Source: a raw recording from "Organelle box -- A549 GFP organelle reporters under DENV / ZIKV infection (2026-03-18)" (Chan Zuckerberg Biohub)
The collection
Live A549 human lung adenocarcinoma cells, each well carrying one GFP-tagged organelle marker, were imaged in 3D every 6 hours on a spinning-disk confocal, in Dengue-infected, Zika-infected and two uninfected wells. It allows organelles and cell shape to be compared across these conditions.

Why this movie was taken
It is one of nine fields of the Zika virus well D4 with this marker, and was not chosen for what it shows. Left panel: GFP-tagged ATG101, a marker for autophagosome formation sites, as a maximum projection that may not span the cells' whole depth; gamma 0.7, fixed contrast, brightest parts can saturate. Right panel: label-free phase of the same field, one plane, reconstructed from brightfield. Four frames, at 0, 6, 12 and 18 h after the first frame; filming began a few hours after virus was added, exact delay and dose not given. 0.353 µm per pixel. No channel reports which cells are infected. Cells can move, divide or detach unseen between frames. Bleaching, drift and focus are not corrected. Fields of one well may overlap and are not independent replicates.

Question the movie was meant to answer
Over 18 h in a Zika-virus-treated well, do the distribution and brightness of GFP-ATG101, and the number, shape and phase texture of the cells, change or stay the same, and does this differ from uninfected wells?

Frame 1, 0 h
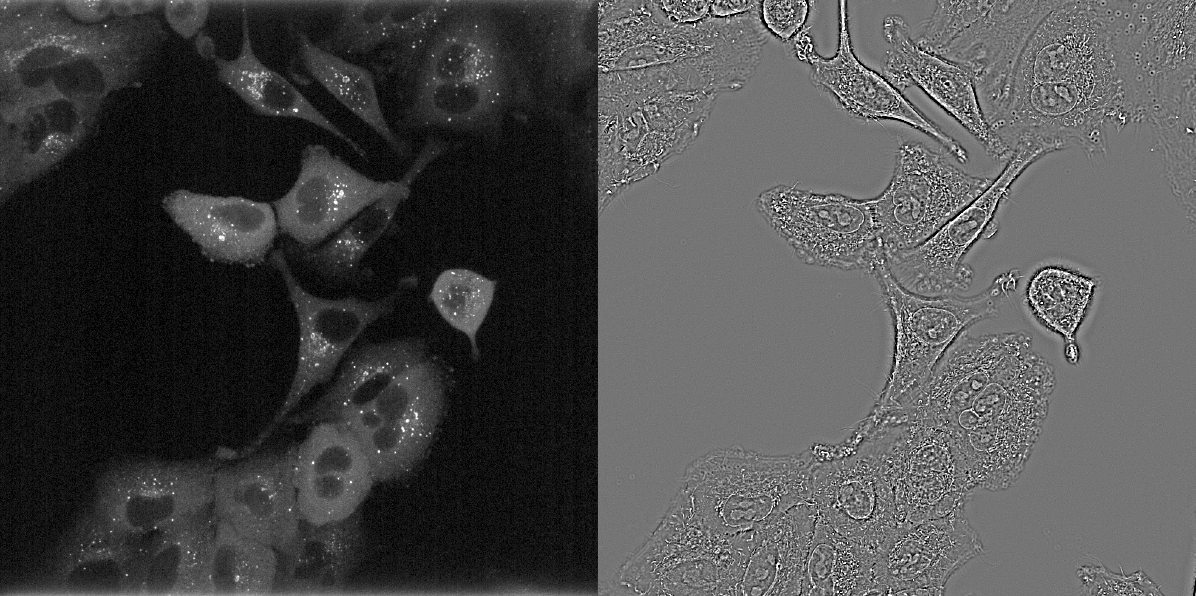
These A549 lung epithelial cells carry GFP on ATG101, which partners ATG13 in the ULK1 complex that starts autophagy. From other work, well-fed cells keep this complex largely dispersed and restrained by mTORC1; when it is activated, it gathers on ER-associated membranes where autophagosomes form. Zika virus remodels the ER to replicate and can alter autophagy in other cell types, so the experiment asks whether the marker and the cells change as infection proceeds.

At this point most of the ATG101 is in the cytosol, giving an even haze that largely spares the nuclei, while nearly every cell also has bright puncta, mostly clustered beside the nucleus. Some puncta look ring-like, so probably not all are early initiation sites; some could be later autophagic or lysosomal compartments. Puncta this early could reflect basal autophagy, tagged-protein expression or a virus response, and one frame cannot separate these.

The cells are mostly spread and attached, in flat islands with spindle-shaped cells bridging the gaps. One compact cell with a trailing process is retracted, perhaps moving, stressed or poorly attached, and a few cells at the upper edge are rounded too. A large cell in the lower island has several GFP-excluding ovals. Phase shows a nuclear outline around them and nucleoli inside most, so they are nuclei, one perhaps belonging to an overlapping neighbour. Uninfected wells hold similar multinucleate cells, so this is probably a trait of the culture. Phase shows no widespread rounding or vacuolation, but infection status is unknown.

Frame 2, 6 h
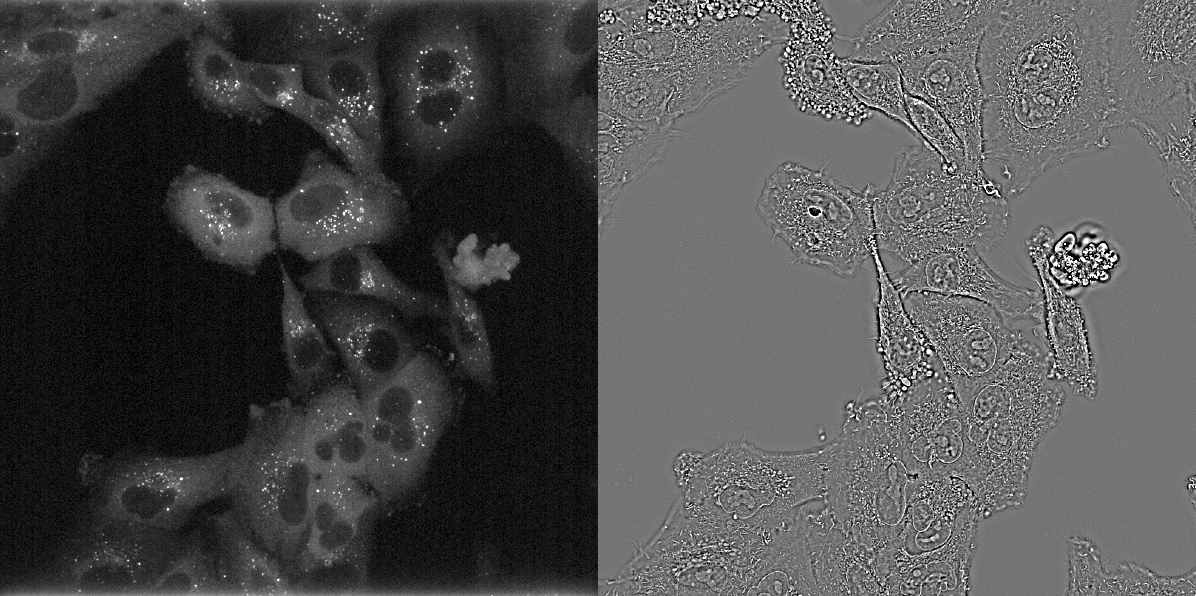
One cell is now dying or severely stressed: a lobed, strongly blebbed body sits near where the compact cell was, its contents refractile in phase. It holds diffuse GFP-ATG101 nearly as bright as the compact cell did, but no distinct puncta, so its membrane has probably not fully ruptured. Blebbing fits apoptosis, but background death would look similar, and in other work A549 cells with intact RIG-I signalling largely resisted Zika-induced death [PMC7349056]. The compact cell may have become this body or respread into the dimmer adjoining spindle cell; six hours unseen leaves this open.

The surviving cells stay attached and have rearranged, with more spread cells filling the gap above the lower island. Beaded margins on a few cells, notably along the upper edge where rounded cells sat before, suggest membrane blebbing or retraction.

ATG101 puncta remain beside nuclei and are more numerous in some upper cells, perhaps from more autophagy initiation, slower turnover or changed cell height. In the right cell of the upper pair bright puncta rise from about 14 to 23; across the field they rise by only about a sixth per unit cell area. The cytosolic pool persists, so there is no wholesale recruitment. More cells in the lower island show several GFP-excluding ovals; phase shows nuclear outlines with nucleoli, so these are multiple or lobed nuclei rather than vacuoles.

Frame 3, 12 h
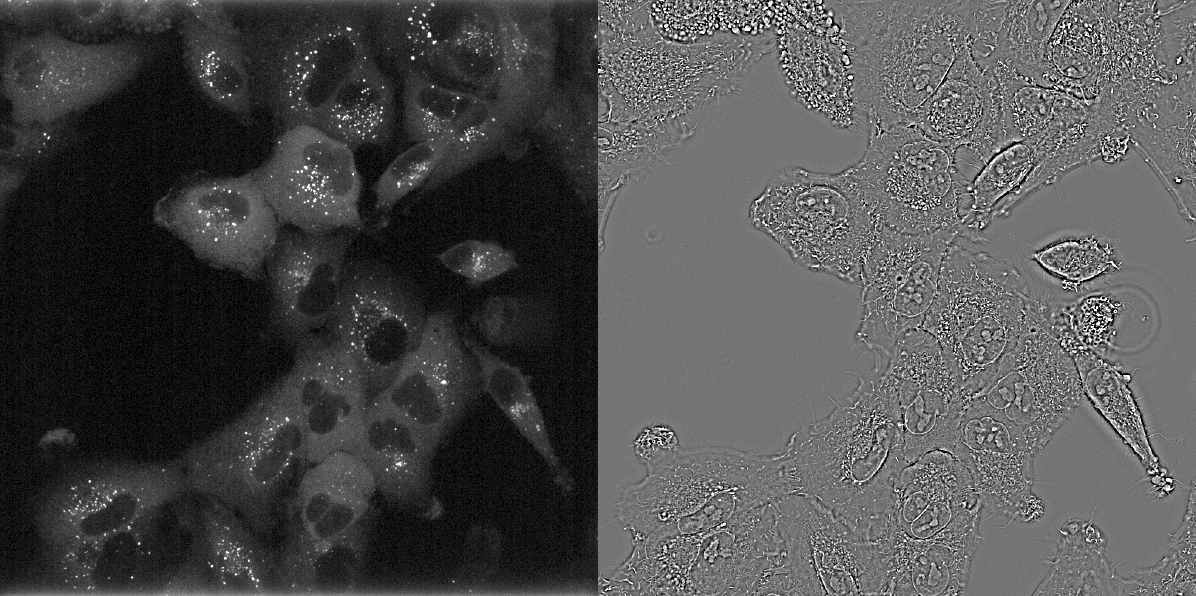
The dying cell has probably lost membrane integrity. A granular body near its earlier position holds only about a fifth of the GFP-ATG101 the blebbed cell had at 6 h, and a thin, balloon-like outline swells from it in phase. Leakage of cytosolic protein after apoptosis (secondary necrosis) would explain this, as would another lytic death. A blebbed knob now protrudes from a cell at the lower island's edge, where that cell already had a blebbed corner at 6 h. It touches the cell margin, so it is probably a blebbing or retracting protrusion rather than a second dying cell.

Most other cells remain attached and motile, closing the gap between the upper pair and the lower island. A compact cell with intact puncta now lies near the former blebbed body; migration or an unseen division could have brought it there. The beaded cell along the upper edge has elongated and keeps its puncta, so beading has not meant rapid death.

ATG101 puncta are brighter and denser beside several nuclei, especially in the upper cells: bright puncta per unit cell area have risen by about half since 0 h, while the cytosolic pool persists. In the left cell of the upper pair the nucleus curves around the cluster. This suggests more recruitment or slower turnover, though cell height and focus could contribute. Four uninfected fields changed less over the same 12 h, from slightly down to about a third up, so a virus effect is possible; which cells are infected is unknown.

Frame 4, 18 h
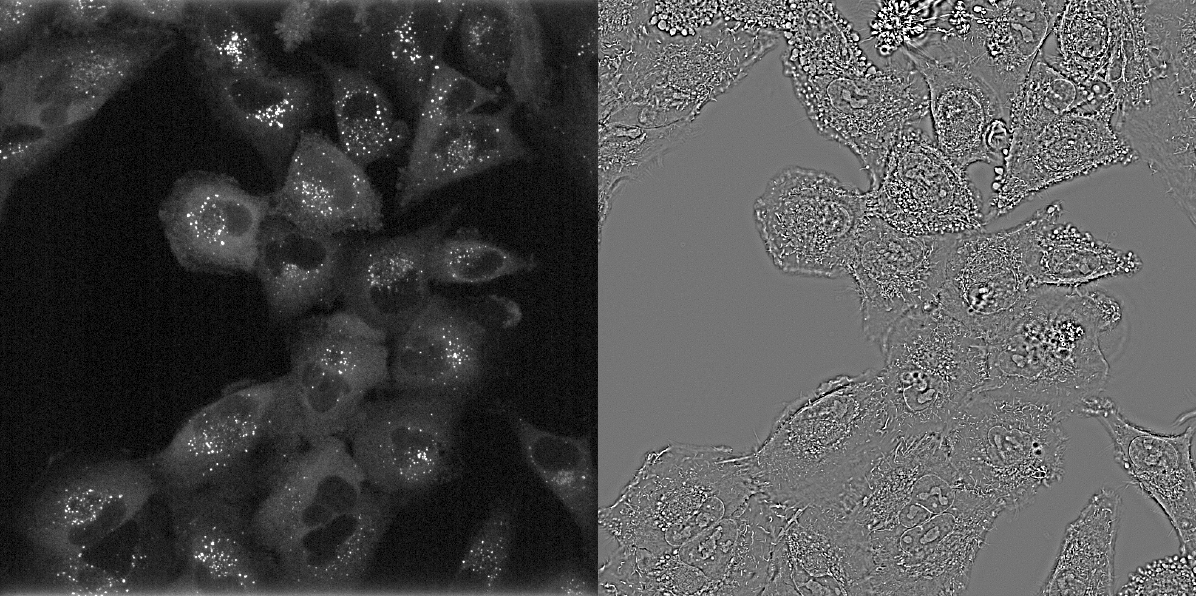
The surviving cells are still attached, and their ATG101 puncta stay concentrated beside the nucleus at nearly the 12 h density, so the increase has almost levelled off. In the left cell of the upper pair, the puncta ring a rounded, granular cytoplasmic zone roughly 8 µm across, where they lay as a cluster before; a cell at the lower island's edge shows a similar ring. Just below the pair, a cluster fills a notch in a nucleus. In other work, Zika replication membranes gather on one side of the nucleus at the microtubule-organizing centre of A549 cells [PMC13288479], but a normal Golgi-centrosome region gathering autophagic or lysosomal vesicles would look similar. The cytosolic pool persists, so recruitment remains partial.

Near the former dead body, a spread cell now has coarse refractile granules over or inside it, and a faint trace of the balloon outline remains beside it. It may have engulfed the remains, be vacuolating, or simply lie beneath debris. Two nearby cells show smaller vacuole-like inclusions, which also occur in an uninfected well. A lobed, refractile body at the upper edge has diffuse GFP but no distinct puncta, much like the blebbed cell at 6 h, so it is probably another dying cell that has not yet leaked.

The compact cell has spread despite its beaded margin, and the blebbed knob at the lower island's edge has gone, withdrawn or shed. Stress and death remain local. Four uninfected fields show no comparable rise in bright puncta over 18 h, but unmarked infection still leaves the cause open.

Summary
ATG101 works in the ULK1 complex, which is known to move from the cytosol to ER-associated membranes when autophagy starts. At 0 h these A549 cells held most of their GFP-ATG101 in the cytosol, with puncta beside most nuclei. Bright puncta per unit cell area rose slightly by 6 h, by about half by 12 h, and then nearly levelled off at about two-thirds above the start, while the cytosolic pool persisted, though dimmer in several cells. More initiation, slower turnover or gathering of existing vesicles could each explain this, and ring-like puncta suggest that some GFP marks later compartments.

The cells mostly stayed attached and motile, closing the gap between the upper pair and the lower island by 12–18 h. Death remained local: a blebbed body at 6 h had lost about four-fifths of its GFP by 12 h, and a refractile body at the upper edge at 18 h, still holding diffuse GFP, was probably a second. Phase texture became coarser in some cells late. Multinucleate cells were present throughout, as in uninfected wells.

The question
This movie and its companions answer the question partly. Here bright ATG101 puncta rose from about 5.7 to 9.4 per 1000 µm² of cell area over 18 h. In four uninfected fields from two wells they began at 3.4–4.9 and ended at 3.1–4.5, changing by −9 to +18%. A second field of this Zika well rose from 2.8 to 5.3, despite poor phase focus at 12 h. So puncta increased in both Zika fields examined and not consistently in controls. The main field already began above the controls, and one Zika well cannot separate virus from well effects. The brightest diffuse signal fell by about a quarter here and by a similar amount in uninfected fields, so its dimming is better explained by spreading or bleaching than by Zika.

Cell cover grew from about 59 to 76% of the field, against 61–67 to 84–88% in uninfected fields; the second Zika field reached 91%, so no consistent loss of cells appears. Cells crossed the edges, so net growth is unknown. Most cells stayed spread, and coarse refractile texture increased in this field but not clearly in controls, although vacuole-like inclusions occur in an uninfected well. Infected cells are unmarked, and fields of one well are not independent.

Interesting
First, at 18 h puncta ring a rounded zone in one upper cell and in a cell at the lower island's edge, and a cluster fills a nuclear notch just below the upper pair. This could be a Zika replication compartment, known to gather at the microtubule-organizing centre in A549 cells [PMC13288479], or an ordinary Golgi-centrosome region. Confidence is high for the arrangement, low for its cause. Staining for viral NS3 or dsRNA, a Golgi marker and LC3 would separate these.

Second, coarse granules occupy a spread cell near the earlier dead body at 18 h, with ATG101 puncta close by. It may have engulfed the corpse, be vacuolating, or lie under debris. Confidence is low to moderate. Imaging every few minutes in 3D with membrane and lysosome dyes would tell.

Third, cells along the upper edge keep beaded margins from 6 to 18 h while remaining attached with puncta, so this is probably sustained, nonlethal blebbing or retraction. Milder beading also appears in uninfected wells. Confidence is moderate, because identity across gaps is uncertain. ROCK inhibition, a caspase reporter and an infection marker would test contractility, apoptosis and virus dependence.

